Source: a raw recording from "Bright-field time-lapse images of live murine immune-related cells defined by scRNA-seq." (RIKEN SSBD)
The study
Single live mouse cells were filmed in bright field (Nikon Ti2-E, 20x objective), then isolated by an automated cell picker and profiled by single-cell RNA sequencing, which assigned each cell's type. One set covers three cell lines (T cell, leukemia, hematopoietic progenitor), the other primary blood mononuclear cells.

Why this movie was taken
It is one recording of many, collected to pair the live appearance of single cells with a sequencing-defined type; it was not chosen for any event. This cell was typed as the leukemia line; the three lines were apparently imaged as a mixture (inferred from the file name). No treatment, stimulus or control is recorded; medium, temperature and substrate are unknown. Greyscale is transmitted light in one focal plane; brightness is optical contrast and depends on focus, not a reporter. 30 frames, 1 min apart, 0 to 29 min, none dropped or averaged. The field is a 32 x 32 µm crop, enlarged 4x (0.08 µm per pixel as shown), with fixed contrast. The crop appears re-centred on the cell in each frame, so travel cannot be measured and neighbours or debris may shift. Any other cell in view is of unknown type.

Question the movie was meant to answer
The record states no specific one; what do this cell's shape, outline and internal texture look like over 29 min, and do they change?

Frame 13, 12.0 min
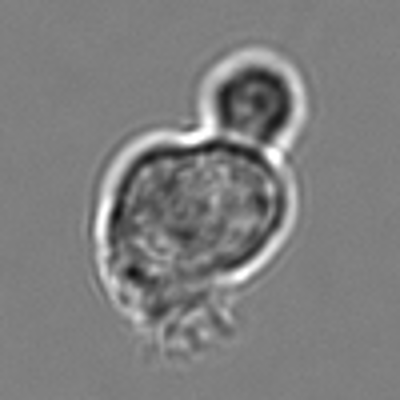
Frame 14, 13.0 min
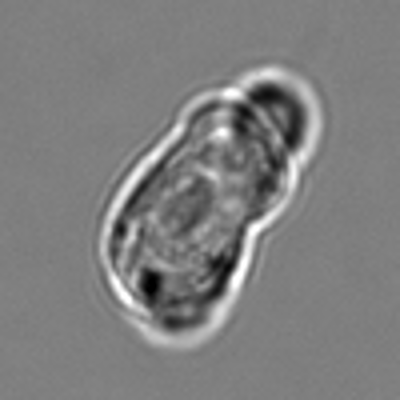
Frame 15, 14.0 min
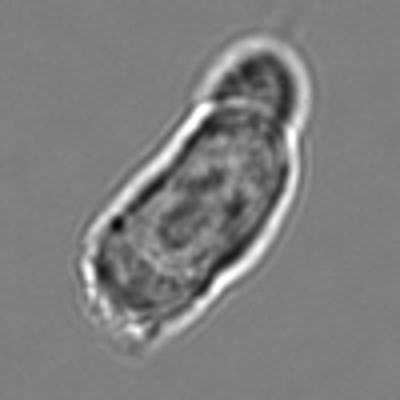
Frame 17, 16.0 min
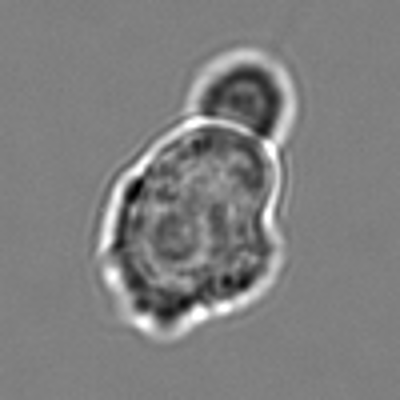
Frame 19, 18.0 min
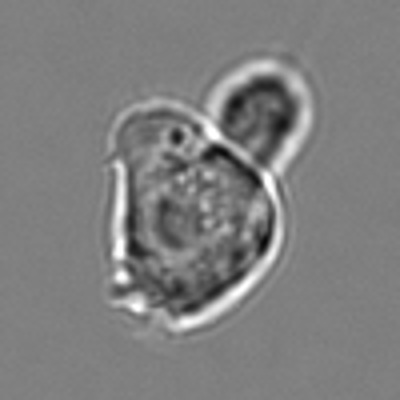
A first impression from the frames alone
Smooth lobes tend to form beside the small body, while most crumpled veils form away from it. Seen in frames: smooth or rounded lobes arise next to the small body at 13, 15, 18, 21 and 26 min. Folded fringes appear roughly opposite at 12, 24 and 29 min, but well to one side at 22 min. A granular lobe beside the veil site at 23 min is also an imperfect fit. Inference: the cell may be stably polarised, with a contractile, bleb-prone cortex near a rear and actin-driven ruffling elsewhere, even while its outline keeps changing. The notes describe the two protrusion types but do not test their spatial bias.

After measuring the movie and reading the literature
Crawling leukemia cell: knob behind, ruffles mostly in front
In one crawling mouse leukemia cell a small knob stays at the trailing end and crumpled ruffles form mostly on the opposite side, but smooth lobes beside the knob are not clearly more frequent than chance.

First what fails or cannot be tested. The claim that smooth lobes favour the knob's side is not supported: 18 of 36 scored outline peaks lie beside it, about as expected (p=0.32). No other opened movie has a lasting knob, so the pattern is known from one cell. Minute-spaced bright field without markers cannot show whether a lobe is a bleb or a veil an actin ruffle, and no blinded scoring was done.

What is seen is a polarised, travelling cell. With the knob set to zero and the 60 degrees around it excluded, crumpled or thin material lay mainly beyond 120 degrees in 16 of 21 frames (share 0.76 against 0.50 by block rotation, p=0.010). It holds with other exclusions (p 0.010-0.023) and in paused frames (8 of 10). Frames 19, 23 and 30 are exceptions.

The crop follows the cell, but a faint background pattern moves with the dish or sensor and gives travel (closure within one pixel). The cell went 113 um net, then nearly stopped after frame 24. In 10 of 10 steps above 2 um in frames 9-29 it moved away from the knob; over all steps 17 of 21, and only 7 of 11 small ones. A faint strand trails from the knob. The knob is therefore at the rear. That it is a uropod is inference. A neighbour moving elsewhere in one step argues against drift, though the progenitor cell's very straight track suggests drift occurs in this dataset.

Two results limit this. The knob barely changes direction, so veils may follow the knob or some image-fixed direction: concentration is 0.82 against 0.81, and covariation is not significant (p=0.11). And other leukemia cells are mixed: two of three keep ruffles on one side, but in one of these ruffle side does not predict travel (4 of 8 within 60 degrees, 4 of 8 beyond 120); the third wanders.

Lobes beside the knob do occur (frames 19, 22-25, 27), largely as the body turns, widens and stalls. A wide body behind a narrow fixed neck will show shoulders, so geometry suffices.

Cropping and enlargement could not create shape-changing veils, but the knob's halo hides nearby ones, hence the exclusion.

The record reports none of this, and no paper was found. The nearest work opened, PMC2808253, already shows front lamellipodium and rear uropod in a leukemic T line. What is left is a label-free description of one mouse cell; blebs on uropod flanks, contrary to PMC5532237, remain a weak possibility.

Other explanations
1. Passive drift with the knob trailing: about 0.08. For: the progenitor cell tracks nearly straight (0.99, 267 um), which looks like drift, so drift exists in the dataset. Against: a neighbour moved about 13 um left while this cell moved about 3 um down (one step, frames 3-4); pauses at 0.3-1.9 um/min.
2. Image-fixed direction (gradient, illumination, tilt) organises the veils, not the knob: about 0.15; not separable in this cell.
3. Knob is a dragged small cell or fragment: about 0.08. For: tight neck and roundness later. Against: one continuous outline with a moving constriction in frames 1-8, continuous interior in frames 23-24. No membrane marker.
4. Lobe bias is geometry and the method of scoring: a narrow neck gives any wide body shoulders. About 0.65 for the lobe half. Supported by 18/36.
5. True blebs beside a contractile rear: about 0.1. For: clear smooth lobes in frame 19 here and in frame 17 of one other leukemia cell, near its strand side. Against: few events, no growth or retraction resolved.
6. Processing artefact: below 0.05 for the veils, since they change each minute but stay on one side. Re-centring and enlargement cannot make them; halo and knob masking do hide veils near the knob, which is why that sector is excluded.

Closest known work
Nearest: PMC2808253 (opened at selected passages). T cells including the CCRF-CEM line migrate with a lamellipodium in front and a uropod behind; nocodazole shifts them to blebbing with frequent turning. Same front-rear division. Differs: human, chemokine-stimulated, drugs; no protrusion angles around a persistent knob. Left as new: only a label-free description in one mouse cell.
PMC7010256 (passages): chronic lymphocytic leukemia cells polarise spontaneously, CXCR4 in front, CD50 in the uropod. Differs: human primary cells, no lobes.
PMC9763939 (passages): confined B-leukemia lines migrate with pronounced uropods. Differs: human, confined.
PMC5532237 (passages): Dictyostelium blebs arise on concave flanks beside pseudopods, not on uropod flanks. The lobes here would be in the opposite place, if they were blebs.
PMC7028084 (passages): T cells with reduced Arp3 bleb at the leading edge. Differs: perturbed, blebs in front.
Not opened: PMC3619129, PMC12456409.

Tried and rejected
Lobe score from outline peaks: contaminated by mask-cut edges near 30 deg and by veil tips; both counts given. Shape against speed: nominal p=0.01, shift null 0.14. Knob-referenced against image-fixed veils: not separable. First rotation test wrapped across the knob gap wrongly; redone, p rises to 0.010. Blob in the fourth leukemia movie (other4) as an independent check of travel: only r=0.59 (y) and 0.74 (x), with some steps disagreeing, probably from poor blob segmentation beside the halo; moderate support only. Travel search limited to 30 px clipped large steps and was redone. Whether the background pattern belongs to the dish or to the sensor is unknown; in the second case stage error adds to travel. Nearly motionless movies show steps of about 0-2 um, which bounds that error together with centring jitter.

